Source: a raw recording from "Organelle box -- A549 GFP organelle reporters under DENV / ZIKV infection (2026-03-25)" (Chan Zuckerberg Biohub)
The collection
Live human lung adenocarcinoma cells (A549), each well carrying one GFP-tagged organelle marker, were imaged in 3D every 6 hours on a spinning-disk confocal in two uninfected wells, a Dengue-infected well and a Zika-infected well. It pairs organelle reporters with label-free phase and machine-predicted nucleus and membrane channels, which are not shown here.

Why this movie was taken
It is one field of an uninfected control well (B5) of the G3BP1 set; nobody chose it for what it shows. Left panel: GFP-tagged G3BP1, a stress-granule marker, normally a maximum projection shown with gamma 0.7. For this field GFP was not recorded in any of the four frames, so the black panel means missing data, not absent protein. Right panel: label-free phase, one plane of a volume reconstructed from brightfield. 0.353 µm per pixel. Four frames, at 0, 6, 12 and 18 h after the first frame. Cells can move, divide or detach unseen between frames, and material outside the single plane is not seen. No correction for drift or focus was added. Fields of one well may overlap and are not independent replicates.

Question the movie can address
Without virus, what do the number, shape, spread and arrangement of the cells do over 18 h, as far as phase alone can show?

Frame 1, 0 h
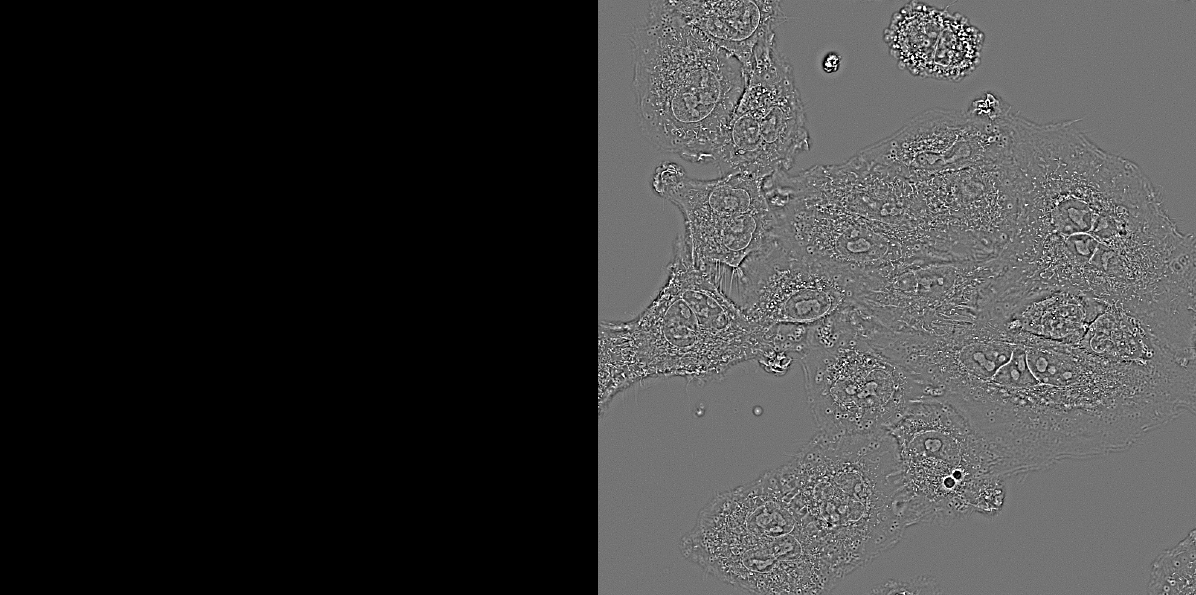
These are A549 cells, an epithelial line from human lung adenocarcinoma. They grip the substrate through actin-driven lamellae and adhesions, hold neighbours through cell-cell junctions, and grow as islands that normally widen by spreading, migration and division. They also carry GFP-tagged G3BP1, an RNA-binding protein that is diffuse in the cytoplasm of unstressed cells and, in other work, nucleates stress granules when translation stalls. GFP was not recorded here, so this field cannot show whether granules are present. It can give an uninfected baseline for cell number, shape and spread, against which virus-induced rounding or loss could be judged.

At the start the culture is subconfluent and mostly well attached. About twenty-three cells, counting those cut by the edge, lie mainly in one loose island, with roughly a third of the substrate bare. Most are flat enough for phase to resolve oval nuclei with large nucleoli, consistent with interphase and active ribosome production. Granules and short threads, probably vesicles and mitochondria, crowd around the nuclei, while thin, organelle-poor lamellae reach into free space. Fine parallel fibres trail from one cell's edge on the island's left side, probably retraction fibres left as that edge withdrew. At right, two small, domed cells meet at a narrow waist marked by a bright dot. They are probably recent daughters, and the dot possibly their midbody. Other nuclei lie in close pairs, from recent division, binucleate cells or overlap. One compact, knobbly body stands apart with a line across its middle: possibly two poorly spread daughters, or a blebbing, stressed pair.

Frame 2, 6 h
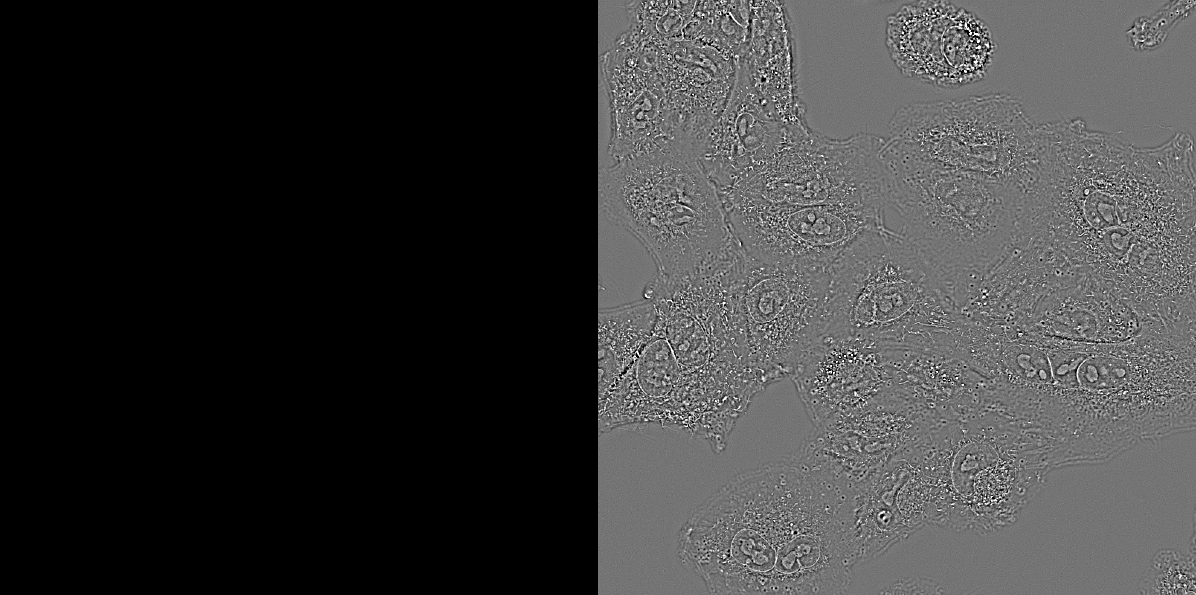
The cells have kept crawling and spreading while holding together, turning the loose island into a more continuous sheet. Bare substrate has fallen from about a third of the field to about a quarter. The left side, where an edge was withdrawing over its fibres, is now covered by flat cytoplasm. Whether the same cell re-extended or a neighbour moved in cannot be told, because the cells there cannot be followed across six hours. The knobbly protrusions that marked several cell edges have mostly gone, probably resorbed or flattened as actin-driven lamellae spread. Adhesion is still being remodelled: a small opening bordered by thin ridges now lies between central cells. More cells crowd the upper left, but migration into the field and division cannot be told apart, and no clear mitotic figure is visible.

The tight pair at right has opened up. One flatter cell with a clear nucleus remains there and the waist and its dot are gone, as expected if daughters had finished separating, though the partner cannot be traced.

The close-set nuclei on the lower right and in the bottom cell remain together, favouring binucleate or multinucleate cells over brief overlap. The compact body also persists, with a smoother rim and clearer nucleus-like outlines. That weakens the idea of a dying pair, though it has barely spread. Nucleoli stay prominent and there is no widespread rounding, as expected without virus.

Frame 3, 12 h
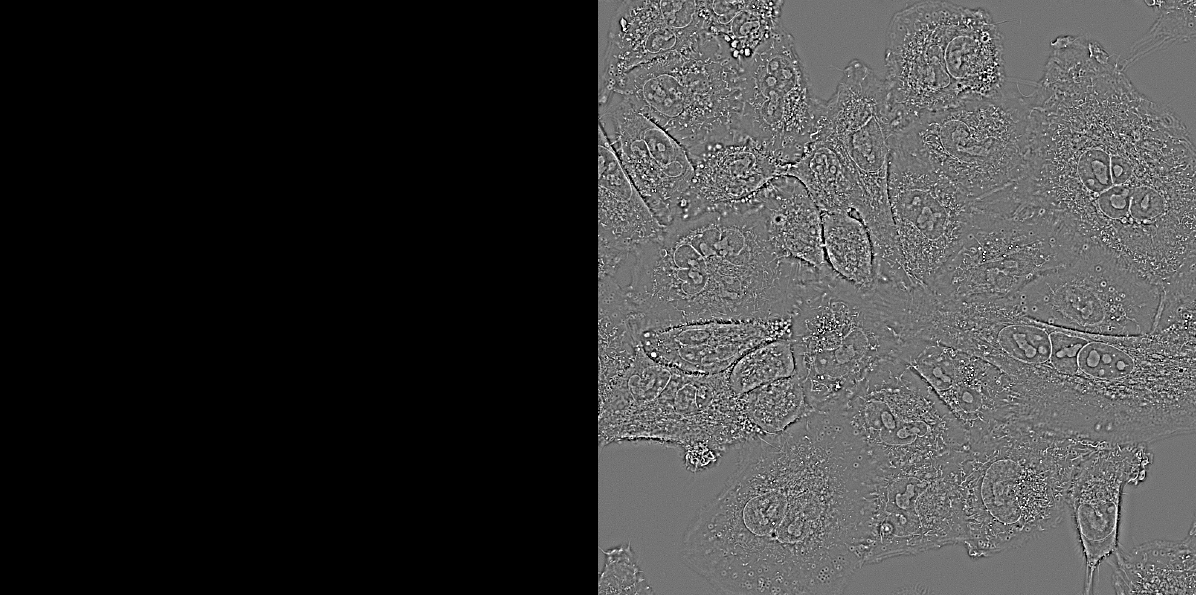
The island is filling its gaps and becoming more crowded: about thirty-six cells, edge cells included, now occupy a field that held about twenty-eight at 6 h, and only about an eighth of the substrate is bare. At left, flat cytoplasm now covers the large notch in the margin. The bottom cell has spread up to meet its neighbours, and the small opening between the central cells has closed. Several small, sharply bordered cells now lie side by side in the left half. In two abutting pairs both partners are domed and show no resolved nucleus in this plane. Their size and pairing suggest recent daughters that have not flattened, but crawling or squeezing by neighbours could also explain them, and no mitosis was caught.

The compact body at the top has flattened into a cell with two clear nuclei that touches the sheet, so it was a viable, slowly spreading cell or pair, not a dying one. The three close nuclei at lower right still sit together, and large cells at left and upper right hold clustered or lobed nuclei, probably from failed cytokinesis. A tapered cell with a thin tail at the lower-right edge was not there before and looks migratory, though its direction cannot be read from one frame. Blebs or knobbly tips appear on several cells, at the lower-left margin, the upper-left edge and the tapered cell, but widespread rounding or loss is absent.

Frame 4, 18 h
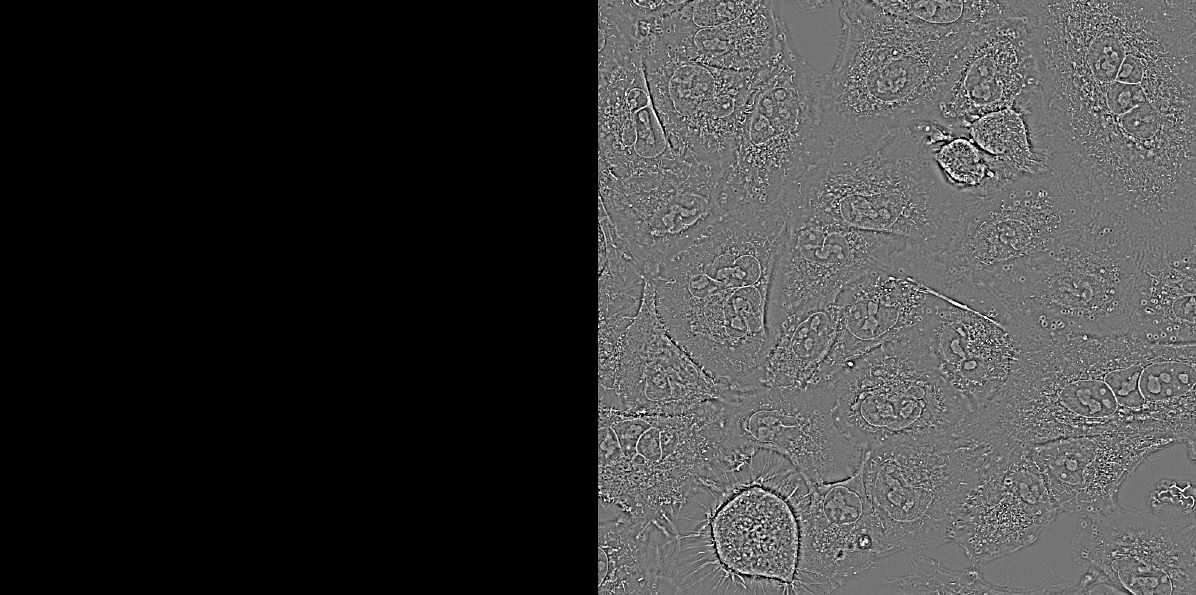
The sheet is now nearly confluent, mainly because its cells have spread: bare substrate has shrunk to a few per cent, while the count stays near thirty-six. At lower left, where the large cell with two nuclei lay, a cell has pulled into a compact body about 32 µm across with no visible nuclear envelope or nucleoli. Retraction fibres radiate around it over much of that cell's former footprint, as when cortical actomyosin rounds a cell for mitosis while adhesions keep it tethered. It is probably that binucleate cell, and early mitosis is the likeliest reading. It is not proven: HeLa cells forced off their substrate in interphase also leave retraction fibres [PMC10165398], and a nucleus lifted above this single plane would be missed. Two compact neighbours at upper centre, about 17 and 20 µm across, may be new daughters, but their separation was not seen. The smaller one carries blebs, so stress or death is possible there.

The small, sharply bordered cells on the left have mostly given way to flat cells with clear nucleoli, which fits daughters respreading after division, though individual cells were not followed. Spreading has narrowed the upper gaps, leaving bare patches mainly at lower right. The four- and three-nucleus cells persist, so multinucleation is a stable feature of this uninfected field. Rounding stays confined to a few cells, with no widespread loss.

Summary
A549 cells grip the substrate through adhesions, push out actin-driven lamellae and stay joined to neighbours, so an island grows as cells spread, migrate and divide. At 0 h, about twenty-three cells formed a loose island, with probable retraction fibres at one edge, a compact body standing apart and, at right, a tight pair joined at a narrow waist, probably recent daughters. By 6 h that pair had opened up, flat cytoplasm covered the fibred edge and most edge protrusions had gone. By 12 h, the compact body had flattened into the sheet as a cell with paired nuclei, and small, sharply bordered cells had appeared on the left, possibly recent daughters.

By 18 h, the sheet was nearly confluent. A cell at lower left had rounded over its retraction fibres, probably the binucleate cell entering mitosis. Two compact neighbours at upper centre may be new daughters, though one carries blebs. Large cells with three or four nuclei persisted, and prominent nucleoli are consistent with continued ribosome production. Division probably contributed to crowding, but no separation was seen directly, and migration from outside the field cannot be excluded.

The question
The movie answers this partly. Without virus, the number of cells in the field, edge cells included, rises from about 23 to 28 at 6 h and 36 at 12 h, then stays near 36 at 18 h; overlapping borders and multinucleation leave an error of a few cells. Bare substrate shrinks from about a third of the field to a quarter, an eighth and then a few per cent, so the last step to near confluence is mainly spreading. Three other uninfected fields also lose bare substrate steadily, though they start emptier and end less covered. Most cells stay flat and spread. Rounding is limited to a few cells and is partly reversible: the compact body of 0 and 6 h has spread by 12 h. Widespread detachment is absent, although individual losses could be missed. Six-hour gaps hide how much growth came from division or immigration. Stress granules cannot be assessed without GFP, and one field cannot represent the well.

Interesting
1. Multinucleated cells appear stable. One cell keeps three abutting nuclei in order throughout, while another's four nuclei, incompletely resolved at 6 h, shift from a cluster to a staggered column. Clustered nuclei also occur in other uninfected fields of the set, so they are not peculiar to this one. Failed cytokinesis is likely, though fusion is possible. I am confident of their persistence, not their origin. Imaging every few minutes with histone and membrane markers would test this.

2. A binucleate cell may enter mitosis. The rounded cell at 18 h, about 32 µm across, occupies that cell's former place, and a neighbour recognisable by a refractile inclusion still lies beside it, so identity is probable. Mitosis is likely but unproven, since interphase cells losing adhesion also leave retraction fibres [PMC10165398]. If correct, its doubled genome and possible extra centrosomes could give a multipolar division. DNA, tubulin and centrosome labels with frequent imaging would show this.

3. Granular organelles gather beside one nucleus in a bottom-centre cell at 6 and 12 h, and that nucleus looks indented at 6 h, unless the cluster simply overlies it. This could be a centrosomal cluster of lysosomes or other vesicles; I am moderately sure of the clustering, unsure of its identity. LAMP1, Golgi and centrosome markers, with nocodazole to depolymerise microtubules, would test it.

